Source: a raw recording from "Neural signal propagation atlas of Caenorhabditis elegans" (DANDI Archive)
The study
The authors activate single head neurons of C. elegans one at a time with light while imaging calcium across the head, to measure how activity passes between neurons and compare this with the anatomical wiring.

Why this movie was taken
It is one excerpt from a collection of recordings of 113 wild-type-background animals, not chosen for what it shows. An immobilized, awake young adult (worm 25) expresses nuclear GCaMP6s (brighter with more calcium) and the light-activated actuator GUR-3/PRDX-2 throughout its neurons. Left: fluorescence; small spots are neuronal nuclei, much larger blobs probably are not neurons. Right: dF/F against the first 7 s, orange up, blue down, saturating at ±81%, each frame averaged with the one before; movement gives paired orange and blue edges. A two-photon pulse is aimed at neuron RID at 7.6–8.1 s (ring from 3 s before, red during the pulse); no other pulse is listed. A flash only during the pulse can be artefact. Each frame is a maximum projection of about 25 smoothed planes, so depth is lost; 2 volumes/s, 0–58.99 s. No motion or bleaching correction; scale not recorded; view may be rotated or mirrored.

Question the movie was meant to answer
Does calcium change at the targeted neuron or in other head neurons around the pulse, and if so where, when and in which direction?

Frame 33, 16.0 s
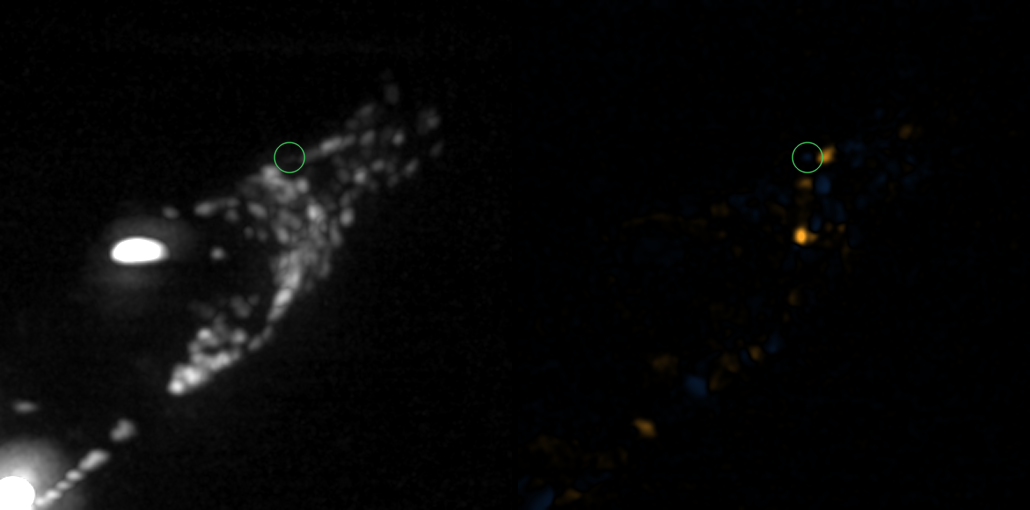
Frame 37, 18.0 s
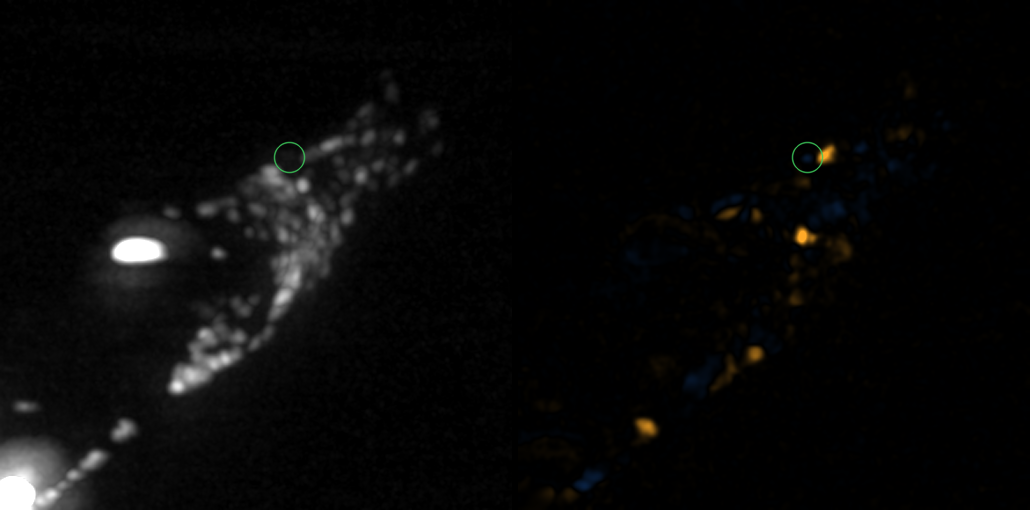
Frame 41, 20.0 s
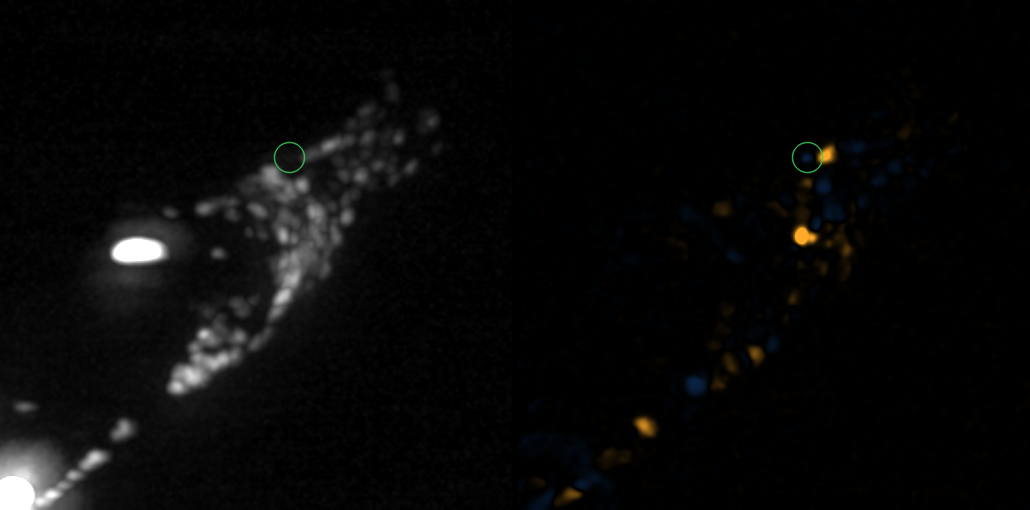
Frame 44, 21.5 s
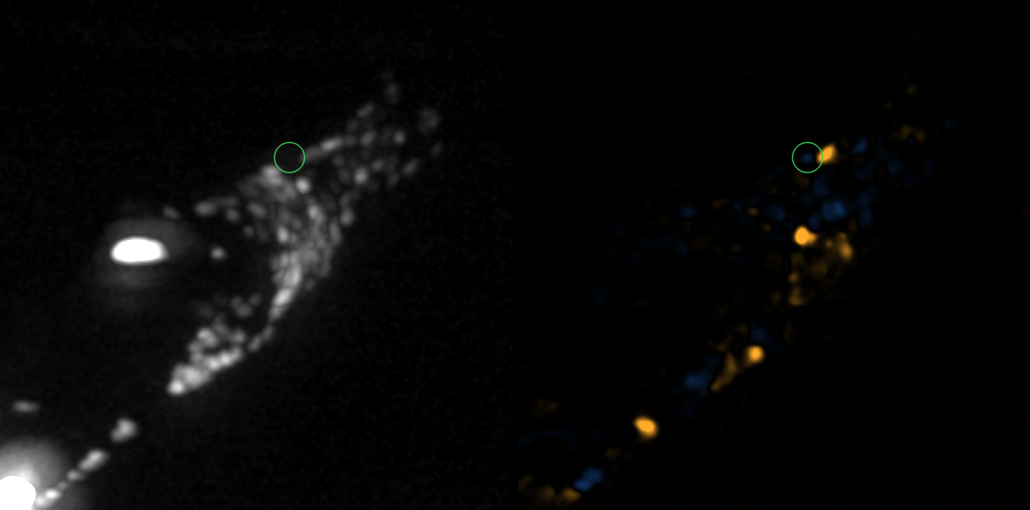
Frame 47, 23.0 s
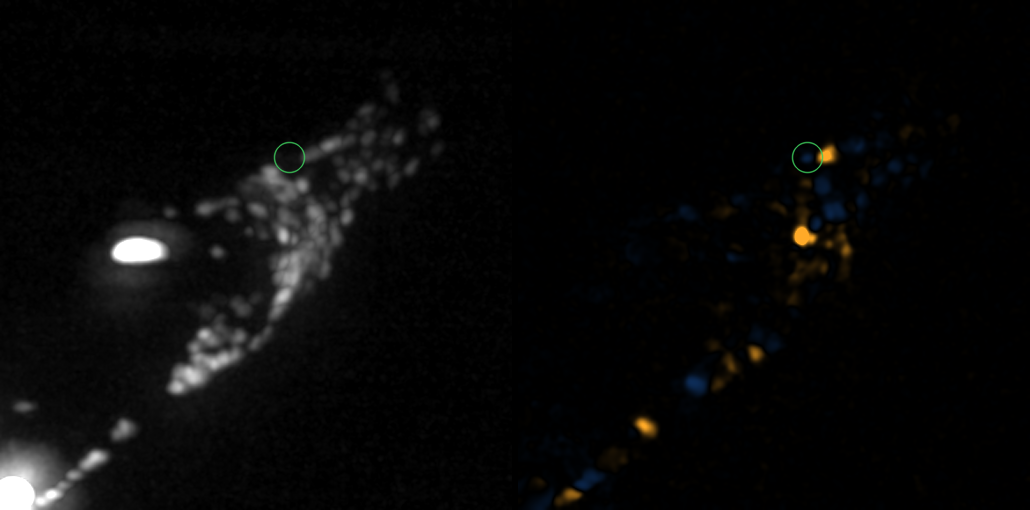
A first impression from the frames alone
Two opposed sets of head neurons leave rest together about 5 s after the pulse and converge again over about 25 s. Seen: from about 13 s whole nuclei brighten smoothly (the deep one to about fourfold near 23 s), while others fade to about 55-70% and mostly turn back from about 28 s. The 13 s before it were quiet. Known: forward and backward command circuits of C. elegans are active in opposition, even in immobilized animals. Inference: a switch of motor-command state. The single onset after the pulse leaves three sources open: spontaneous, slow peptide signalling, or a general light response.

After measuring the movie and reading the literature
Worm brain flips state after RID pulse
In one worm, about four to five seconds after a laser pulse at the neuron RID, 7 of 66 measured spots brightened while 6 dimmed, and 11 of these 13 were clearly on their way back by 42 s; this looks like the known switch between forward and backward command states, and one event cannot show that the pulse caused it.

This rests on one event in one animal. The tests that would settle cause were not possible: no other movie has an RID pulse, none is pulse-free, and no cell except the target is named.

What is seen: the head was quiet for 11-12 s, about 4 s beyond the laser pulse. Then 7 of 66 measured spots brightened and 6 dimmed, while 45 hardly changed and the median stayed at 1.01. A deep nucleus rose fourfold and a dim dorsal one beside RID almost fivefold; spots in the ventral ganglion and cord fell to 50-70%, next to others that rose. All 42 rising-falling pairs correlate negatively, though some weakly (-0.11).

Timing is less tidy than the finding says. Rising onset is firm, 12-13 s. Falling onset is not: 12.0 s with an interval of 6.5-13.5 by one method, 15-17 s for four hand-picked spots by another. By 42 s, 7 of 7 rising and 4 of 6 falling spots had recovered by 42-77%; two anterior ones had not.

Could processing produce it? The left panel is not time-averaged and does not depend on the baseline used for dF/F. Maximum projection can merge or hide overlapping cells, so magnitudes and counts are approximate, but it does not make separate spots along the cord move in opposite directions. Shift was ≤0.1 px and tracked regions agreed. Excerpting matters for cause: the clip is cut around a pulse, so a switch within it will follow the pulse most of the time, and I have no spontaneous rate for this animal.

The best reading is a motor-command switch, probably towards a reversal-like state. Opposed, slow AVA and RME groups in immobilized worms are published (PMC13661047), the nearest paper I opened; what is new is one more example after an RID-aimed pulse. Direction and identities are inferred.

The target spot did not brighten after the pulse. It stepped to 70% (66 others 83-107%), dipped with the falling group and ended near 60%. By z-score another nucleus dropped more. Bleaching by the pulse plus a state-dependent dip fits; inhibition is not excluded.

Against a causal link: no visible RID activation, and RID activation is reported to prolong forward movement. For it: onset within five seconds of the only pulse. Group changes follow pulses in 5 of 5 other movies, but balanced opposition followed none of their 10 pulses, which neither establishes nor excludes an RID effect. The source paper pools RID responses and, in passages read, does not describe this switch.

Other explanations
1. Slow peptide output from an activated RID (about 10% overall). For: the atlas reports many RID responses, three shown to depend on unc-31, and accepts RID trials without an extracted autoresponse. The dim dorsal spot beside RID could be URX, a reported responder (position only, untested). Against: no calcium rise at the target after the pulse and sustained RID activation prolongs forward runs.

2. Pulse silences, bleaches or damages RID, releasing a reversal state (about 8%). For: step to 0.70 at the pulse. Against: photobleaching alone explains a lasting loss (still about 0.6 at the end) with no change of activity; the paper shows the spot bleaches tagRFP-T in its target. Single channel, so not separable.

3. General light response or off-target activation (about 13%). For: group changes after other pulses. Against: the adjacent dorsal spot begins about 4 s late, not at the pulse.

4. Motion, focus, bleaching, projection or averaging as the source (<4%). Against: tracked equals fixed in direction, median nucleus 1.01, 45 of 66 stable.

5. Several unrelated or partly related cells rather than one command state (about 20%). For: uncertain falling onset and 2 of 6 not returning on time. Against: 42 of 42 negative pairs in one episode.

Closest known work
Nearest: PMC13661047 (opened, passages read). Immobilized worms, anti-correlated, long-lasting, bistable AVA and RME clusters; it credits Kato 2015 with the same. Same: opposed slow groups in held worms. Differs: bacterial stimuli, drug paralysis, cells identified, no RID pulse. Left as new: only one further example, following an RID-aimed pulse.

PMC6624016 (opened, passages): models motor-command states in Kato's immobilized recordings with AVA, AVE, RIM, AIB, RME, VB, RID. Differs: no stimulation.

PMC5120884 (opened, passages): RID low in reversals, high in forward; activation prolongs forward runs. Differs: moving worms; expected effect opposite.

PMC10632145 (opened, passages): pooled RID-evoked responses.

PMC11228852 (opened, few passages): strain paper; nothing relevant in what I read.

Kato 2015 itself not opened.

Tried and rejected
Global and local motion as the cause. Bulk bleaching or focus drift. Strictly simultaneous onset: not established for the falling set, whose estimates range from 12 to 17 s by method. A first multi-movie metric (lagged difference) gave up to 11 dimming nuclei late in the main movie and 16 in rec_16073062 even before its pulse, so it was judged motion-sensitive and replaced by a check. Hand-picked falling set: (302,185) and (377,165) fitted worse, r -0.06 to -0.39 and -0.33 to -0.73 with the rising spots, and were left out of the pooled onset; the automatic sets in a check remove that choice. Correlations as significance. A fall of RID activity as fact: bleaching cannot be separated.

